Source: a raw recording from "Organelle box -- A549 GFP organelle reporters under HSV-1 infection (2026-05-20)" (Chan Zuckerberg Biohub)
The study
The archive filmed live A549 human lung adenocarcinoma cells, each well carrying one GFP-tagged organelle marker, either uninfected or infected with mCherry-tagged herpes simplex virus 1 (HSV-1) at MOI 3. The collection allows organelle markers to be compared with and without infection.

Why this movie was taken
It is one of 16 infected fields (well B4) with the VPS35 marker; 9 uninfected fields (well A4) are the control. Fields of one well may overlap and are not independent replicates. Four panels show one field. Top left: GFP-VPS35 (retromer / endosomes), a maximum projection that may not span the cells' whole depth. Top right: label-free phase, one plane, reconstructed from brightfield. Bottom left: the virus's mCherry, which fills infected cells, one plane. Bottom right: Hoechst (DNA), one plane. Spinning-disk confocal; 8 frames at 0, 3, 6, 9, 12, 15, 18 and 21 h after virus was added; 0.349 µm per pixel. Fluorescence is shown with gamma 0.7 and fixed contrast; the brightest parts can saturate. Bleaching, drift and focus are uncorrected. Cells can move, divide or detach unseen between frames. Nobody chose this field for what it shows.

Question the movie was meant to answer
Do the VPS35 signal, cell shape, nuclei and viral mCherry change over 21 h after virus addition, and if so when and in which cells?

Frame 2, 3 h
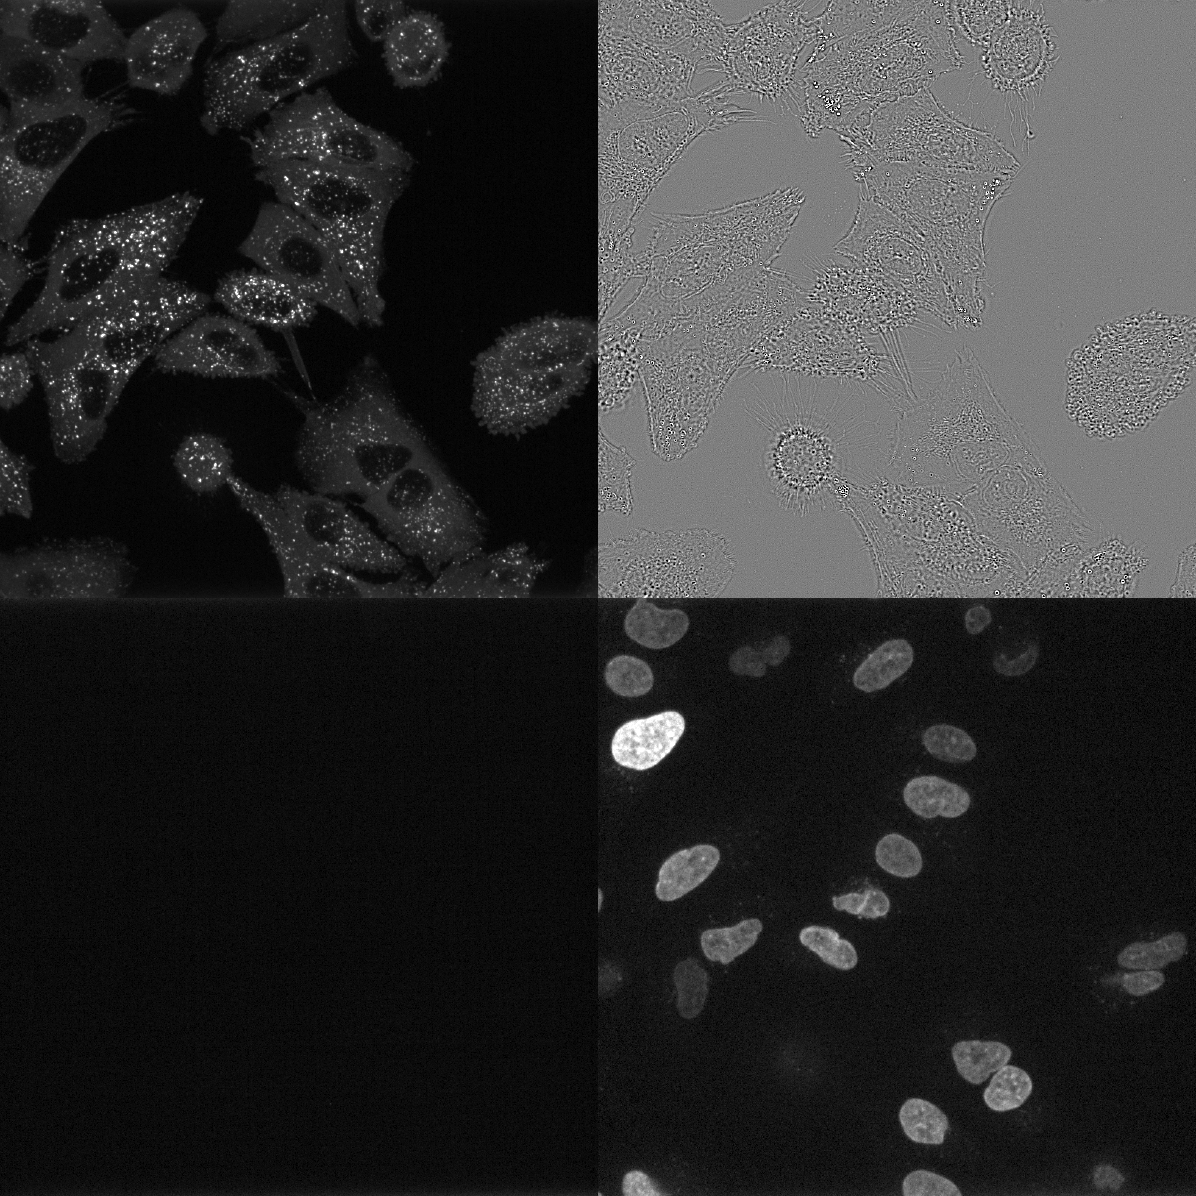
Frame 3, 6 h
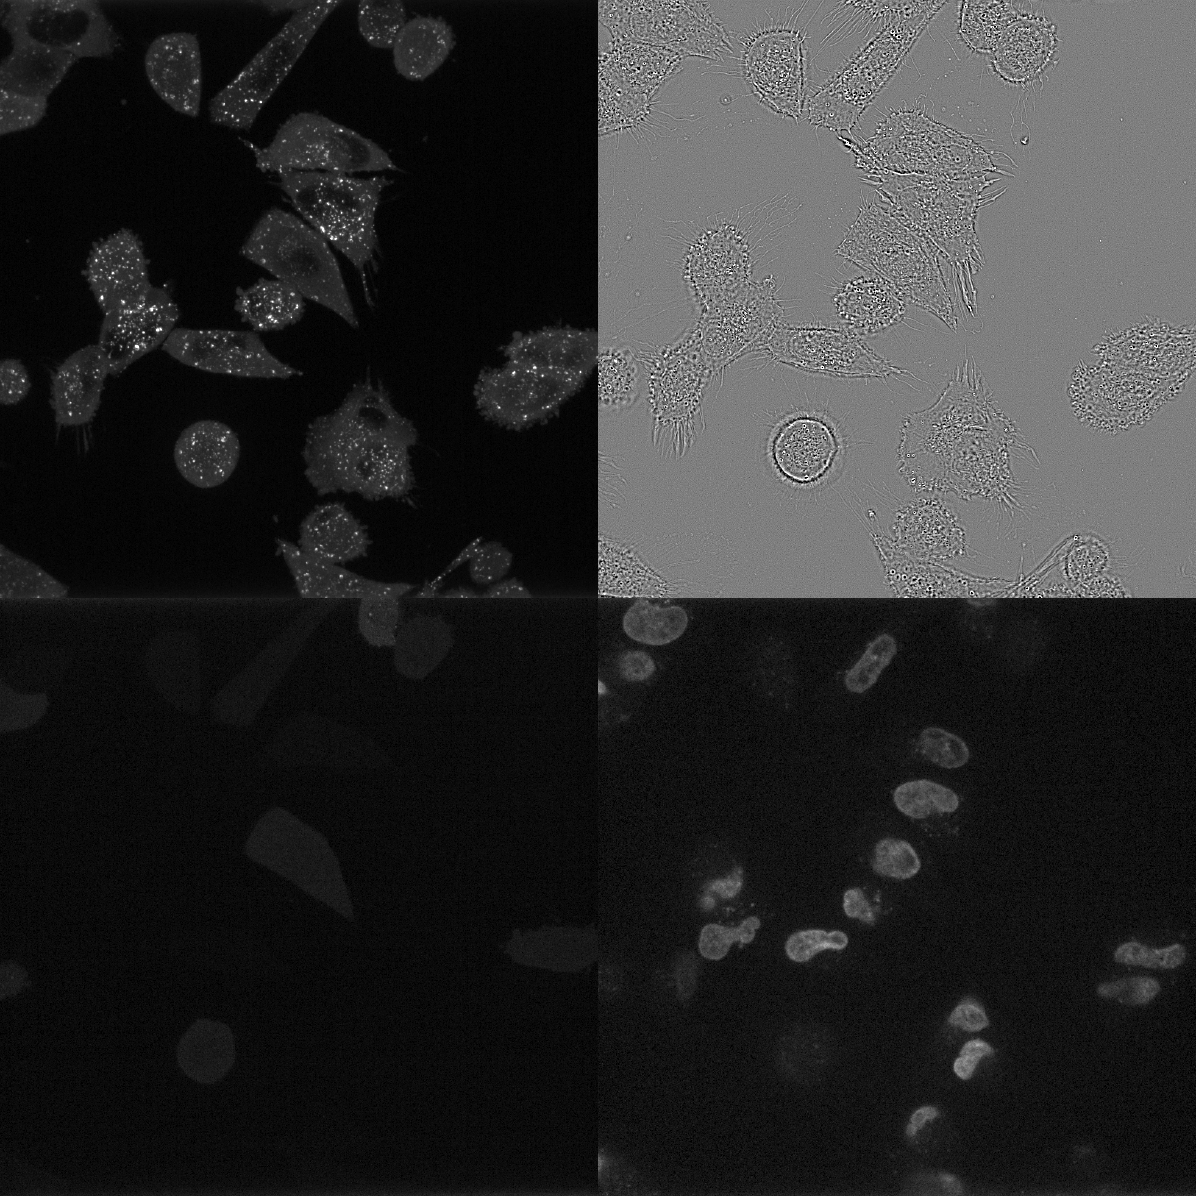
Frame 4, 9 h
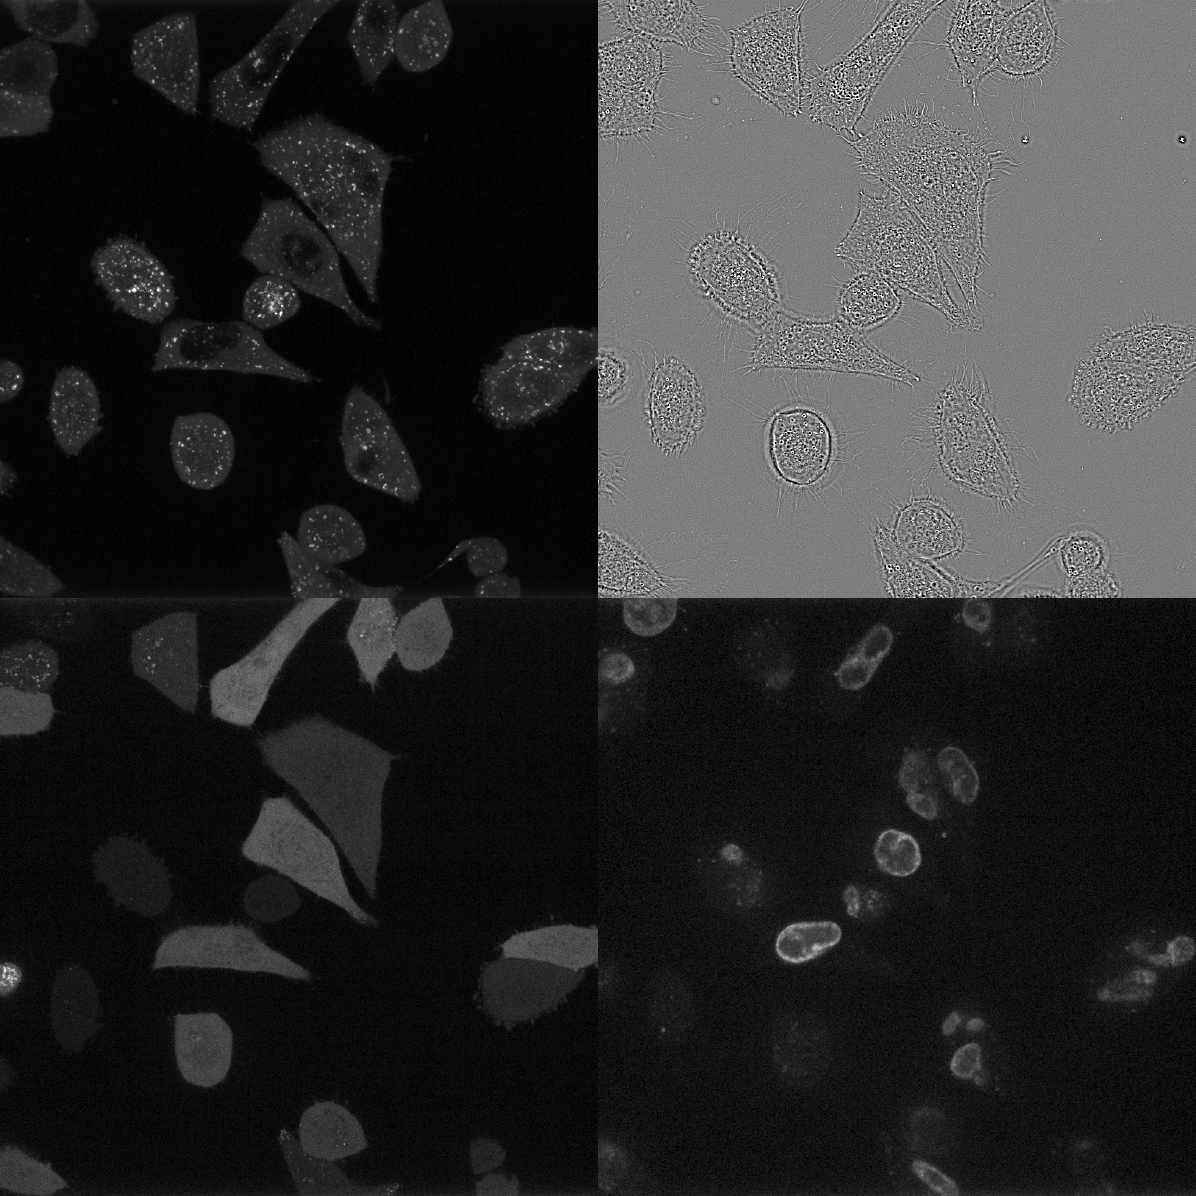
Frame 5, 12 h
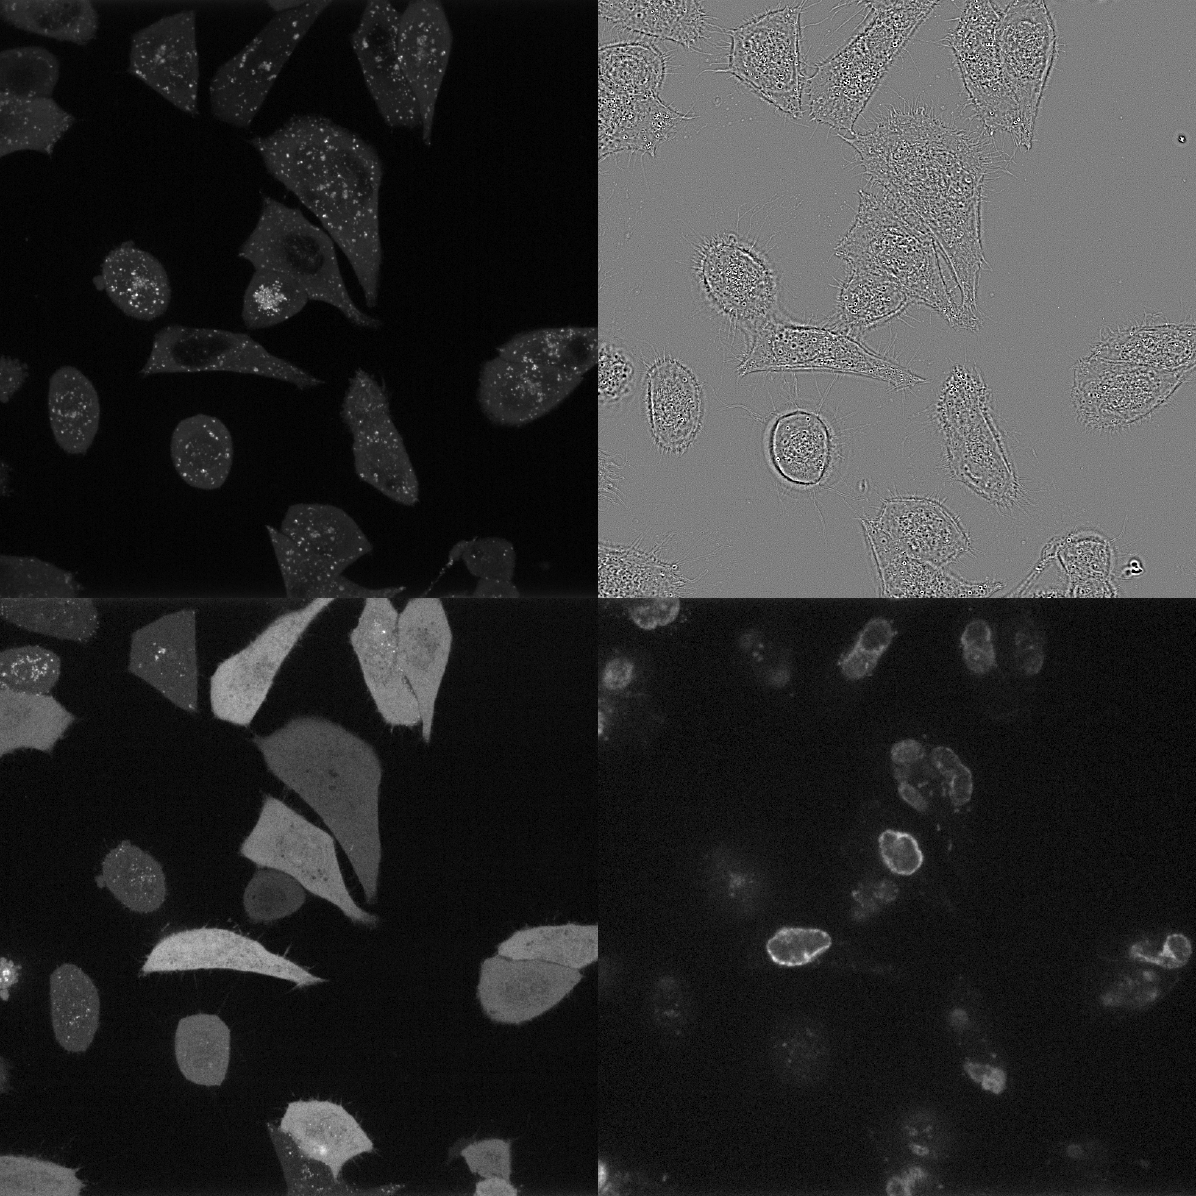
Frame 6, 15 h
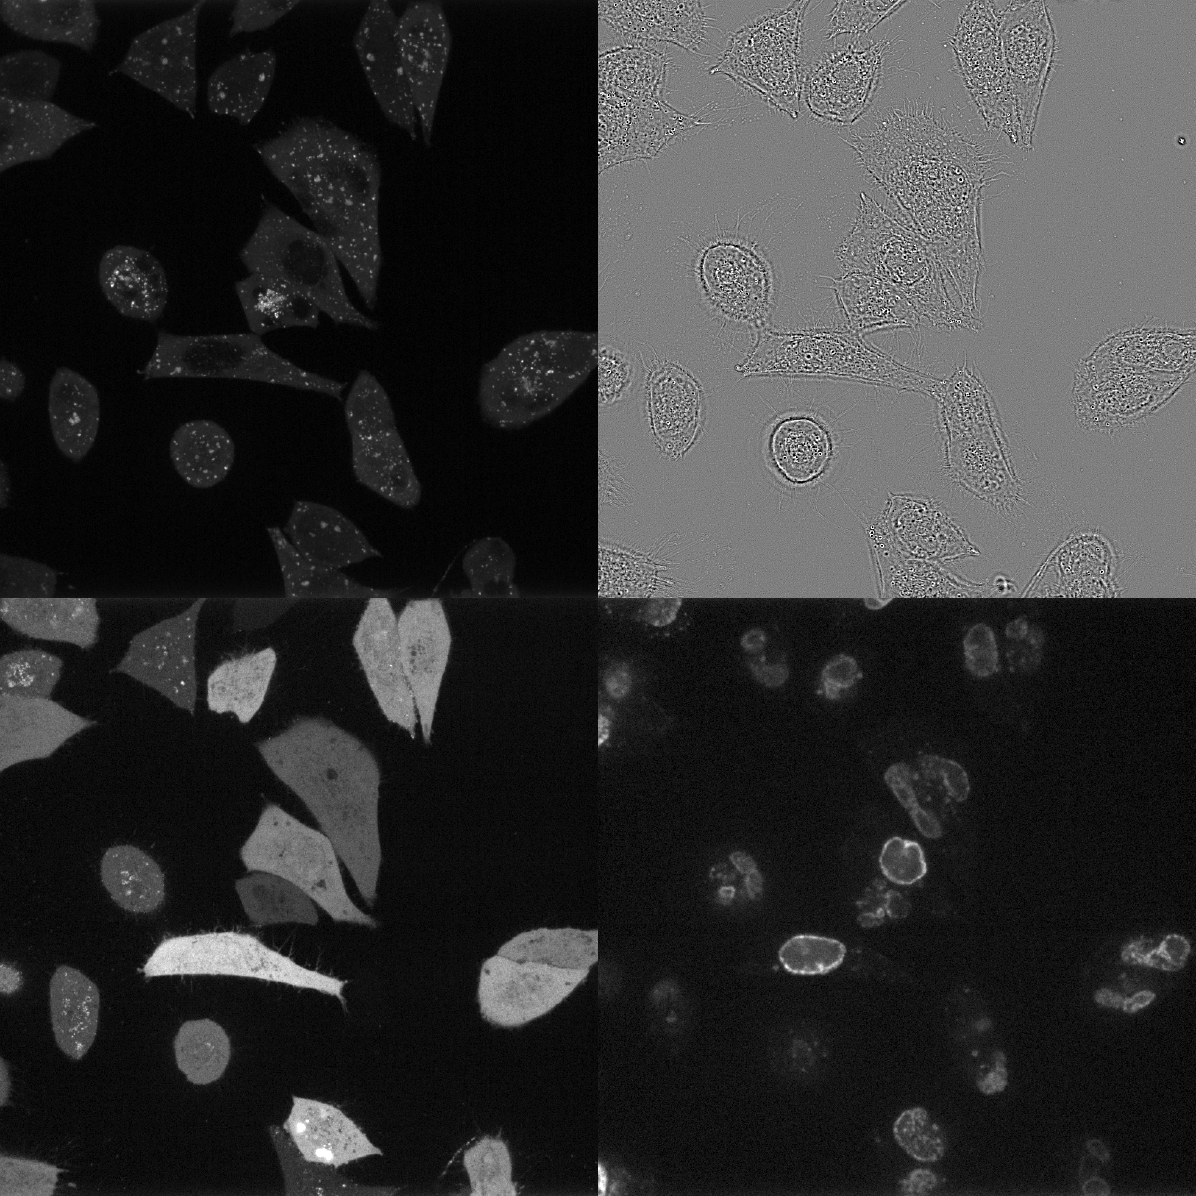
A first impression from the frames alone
A cell that contracts and whose nuclei break up, yet never expresses the reporter, later re-spreads and keeps its retromer puncta. Frames (as tracked in the notes): this cell contracts with its neighbours, goes from two oval nuclei to several pieces by 9 h, stays mCherry-negative to 21 h, partly re-spreads by 18 h, and loses only about a sixth of its VPS35 signal while most tracked positive cells lose about 40-60%. Known: abortive or silenced HSV-1 infection occurs in culture. Inference: contraction and nuclear break-up can be separated from late viral expression, while retromer loss may need it. It is one cell, so uninfected bystander, abortive infection and prior multinucleation remain open.

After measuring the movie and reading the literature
One "virus-negative" cell is probably two cells
What looked like one infected-dish cell with broken nuclei and no virus signal is most likely two touching cells, one of which shows a very faint virus signal from 15 h, and whether its retromer signal was spared depends on how it is measured.

Tests the claim needs but that cannot be run here: staining for early viral protein or viral DNA to tell an abortive from an uninfected cell, and UV-inactivated virus. So the cause is untested.

The object exists. It is the only one in the main field still mCherry-dark at display contrast at 21 h. It contracts by 9 h, re-spreads by about 23%, starts with two nuclei and ends with several Hoechst pieces.

It is most likely two cells. From 15 h a faint mCherry signal fills only its upper part and stops where phase and GFP show a waist or line. The step is 2.9-3.0 grey levels; the same masks slid over background reached it in 0 of 539, 521 and 600 overlapping placements, though the largest background values came close. Distance-matched comparison argues against glow from the bright neighbour. The upper part holds the nucleus that becomes pieces, the lower a single lobed nucleus. Against this, no membrane is clear at 0-3 h.

The retromer claim depends on the measure. For it: total GFP falls only 20% from 9 to 21 h, while 7 of 8 tracked positive cells in four infected fields lose 36-64%; spot number falls 16% against at least 40% in 8 of 8; and mean GFP lags between 9 and 15 h. Against it: mean GFP falls 34%, inside the positives' 20-42%; spot density falls 30%; and the lower, mCherry-dark part loses 35% of its mean and 68% of its puncta intensity, while the weakly positive upper part loses less. If VPS35 loss needed viral expression, the reverse would be expected. Total signal in a maximum projection scales with spread area: the object grew while most positives shrank, and the one positive that grew lost only 17%. Projection could therefore produce the apparent sparing. Likewise the contrast scaling hid the faint mCherry, and a single Hoechst plane can make nuclear pieces come and go. Bleaching is small: two uninfected fields lose 5-7%.

Contraction before visible mCherry is general in this field: cell cover falls from 52% to 39% by 3 h, when no cell area passes the mCherry threshold. Two of two uninfected fields spread instead. None of three other infected fields, from the same well, has a negative cell at 21 h. Lobed nuclei also occur in an uninfected field.

The nearest opened paper, PMC6570482, already describes reporter-negative exposed cells and late starters. The record reports no result. What is left is one dark, contracted lower cell whose infection is unknown; the finding as written should not be carried forward.

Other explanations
1. Glow from the bright neighbour's tip, not upper-cell mCherry: for, the tip touches at 15-18 h; against, at equal distance from bright pixels the upper part is 2-3 grey levels above outside, nearly flat with distance, and the signal persists after the tip withdraws. About 5%. 
2. One binucleate, abortively infected cell (first reading): for, no clear boundary at 0-3 h; against, the mCherry step. About 10%. 
3. Lower cell is an uninfected bystander: for, no mCherry (at or below outside); against, it contracts and its mean GFP falls 35%, while 2 uninfected fields do neither. About 35%; needs ICP4 staining. 
4. Lower cell infected with restricted or late expression: for, contraction precedes visible mCherry over the field; against, nothing viral is seen in it. About 60%. Not testable here. 
5. Retromer really is spared when the reporter is absent: for, total GFP, spot number and the 9-15 h lag; against, mean and spot density (5.7 to 4.0 per 1000 px, -30%; positives -9 to -73%), and the lower, darkest cell loses most. About 12%. 
6. Bleaching explains the GFP fall: against, uninfected fields lose 5-7% from 9 to 21 h. About 3%. 
7. Nuclear pieces are pre-existing lobes or focus (one Hoechst plane): for, lobed and clustered nuclei exist in uninfected A4_5 at 0 h and pieces come and go between frames. May contribute; about 30%.

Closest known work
Nearest opened: PMC6570482 (passages): live imaging and single-cell RNA-seq of HSV-1 ICP4-YFP at MOI 2 in fibroblasts; 818 of 1814 exposed cells (45%) ICP4-negative and read as abortive; onset varies, with later secondary peaks. Same: reporter-negative and late cells. Differs: fibroblasts, immediate-early reporter, no VPS35. Left as new: nothing established; only an untested hint about VPS35 and shape in one dark cell. 
PMC10374626 (passages): HSV-1 in HeLa and A549, abortive low expressers, secondary infections and changed uninfected neighbours. Differs: fixed cells; no retromer in the passages read. 
PMC10317221 (passages): HSV-1 lacking VP22 spreads without cell rounding; rounding returns with late protein translation. Differs: mutant virus, fibroblasts. It bears against shape change without late expression. 
PMC8066283 (abstract only): ectopic VPS35 lowers HSV proliferation. 
PMC2882321 (abstract only): ICP0 dismantles microtubules.

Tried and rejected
Round cell at x~270, y~305 as the target: rejected, positive from 9 h; its segmentation merged with neighbours in a check, so those numbers are unused. Whole-object mCherry test hid the split; replaced by a profile, a sliding-mask null and a distance-matched glow test. My first draft gave only mean GFP and called sparing absent; area-summed GFP and spot counts went the other way and are now reported. The upper/lower cut at y=430 is fixed and may miss the true boundary at 9-12 h, so per-part values are approximate. Positive cells were matched automatically by position; not checked by hand. Not run: ICP4/ICP0 staining, viral-DNA detection, UV-inactivated virus (need new experiments); the other 12 infected fields (not available).

